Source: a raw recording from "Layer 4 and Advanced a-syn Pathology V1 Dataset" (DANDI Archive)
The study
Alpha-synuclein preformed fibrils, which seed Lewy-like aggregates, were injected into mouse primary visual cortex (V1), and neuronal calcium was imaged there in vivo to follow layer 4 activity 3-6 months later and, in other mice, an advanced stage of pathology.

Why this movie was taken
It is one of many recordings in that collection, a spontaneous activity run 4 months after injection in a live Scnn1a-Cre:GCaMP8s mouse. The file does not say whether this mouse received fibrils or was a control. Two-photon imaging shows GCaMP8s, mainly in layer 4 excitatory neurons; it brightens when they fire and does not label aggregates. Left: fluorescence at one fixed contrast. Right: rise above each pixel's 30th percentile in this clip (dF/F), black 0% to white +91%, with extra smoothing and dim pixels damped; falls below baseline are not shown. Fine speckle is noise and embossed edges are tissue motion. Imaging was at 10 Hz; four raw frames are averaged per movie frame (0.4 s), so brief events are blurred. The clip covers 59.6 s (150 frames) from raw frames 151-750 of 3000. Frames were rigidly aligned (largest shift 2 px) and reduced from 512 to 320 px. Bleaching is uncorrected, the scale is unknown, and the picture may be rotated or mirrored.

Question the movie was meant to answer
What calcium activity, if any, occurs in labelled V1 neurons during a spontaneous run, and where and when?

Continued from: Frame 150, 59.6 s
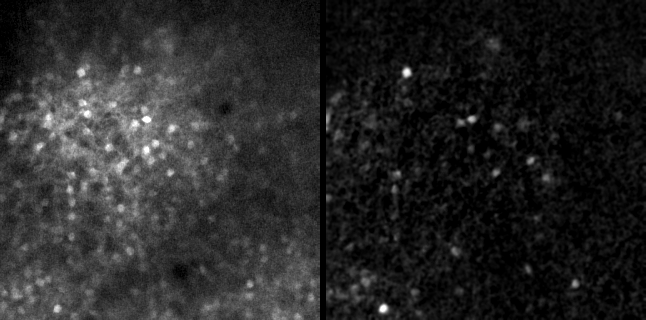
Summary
Excitatory neurons, mainly layer 4, fired sparsely and in turn. Each brightened as calcium entered with spikes and dimmed as it was cleared, usually over one to several seconds. No burst recruited the whole population: of about 200 sites followed, at most about thirty stood clearly above their surroundings at once. Three cells carried unusually long activity. One in the patch was saturated until about 6 s, quiet by 10.8 s and saturated again at 15.6–18.8 s. One at the patch's outer flank stayed high for about the first 21 s. One at the upper edge was strong at 11.6–13.6 s and again at 28.4–34 s, then silent by 38.0 s.

Small groups sometimes rose together: a short row at the dense patch's lower border (11.6–12.4 s) and about five cells near one corner (42.8–44.0 s). More often, neighbours went separate ways, as in the touching trio at 18.8–23.6 s. Diffuse signal, probably from dendrites and axons plus tissue motion, rose and fell across the whole field, often about every two seconds. Movement blurred the tissue at 50.8–51.6 s, nearly all cells dimmed at 54.4–55.2 s, and sparse firing resumed by 56.0 s.

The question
The movie answers it clearly for strong somatic events and partly overall. Labelled V1 neurons were active spontaneously, inside the dense patch and scattered beyond it, with a changing set of cells, some of which came back. The frames at 0.0, 10.8, 25.2, 32.8 and 59.6 s show this turnover, and 42.8–44.0 s gives the best case for local co-firing. Diffuse events (such as 6.0, 11.2 and 31.6 s) and weak somatic changes are uncertain because the tissue moved. Frame averaging hides brief events, and calcium does not give spike counts. One clip from a mouse of unknown treatment cannot show whether alpha-synuclein altered this activity.

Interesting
1. A few neurons held high calcium for seconds, the flank neuron for about 21 s, far longer than jGCaMP8s itself takes to dim (half-decay about 0.2 s in fly neurons [PMC10060165]). All three later cleared it, so I favour sustained or repeated firing over a fixed calcium load, without being sure. In the upper-edge cell, dF/F fell below baseline at 0.0 s, so frequent activity may have raised its baseline and hidden some firing. Targeted electrical recording and a baseline from the full run would test this, then comparison of known fibril and control mice; fibril-seeded mice had raised spontaneous activity in layer 2/3 of somatosensory cortex [PMC8643497].

2. The corner group may be a recurrent ensemble or share thalamic input. I am fairly confident it co-fired, because its members rose within about half a second of each other, followed nearly the same course, and raised the diffuse signal only around themselves. Look for repeats across all 3000 frames against shuffled data, then test shared visual tuning or silence thalamic input.

3. The near-quiet at 54.4–55.2 s followed probable movement and could be a network down state or an arousal change. The diffuse signal fell about twice as far as the contrast of steady somata, so dimmer illumination alone is unlikely, but depth could contribute and confidence is moderate at best. Similar field-wide fluctuations, spaced about two seconds apart, appear in clips from two other mice, and in layer 2/3 of V1 such neuropil signal is coherent over at least 200 µm [PMC5519560]. Record pupil, running and local field potential, with a calcium-insensitive reference label.

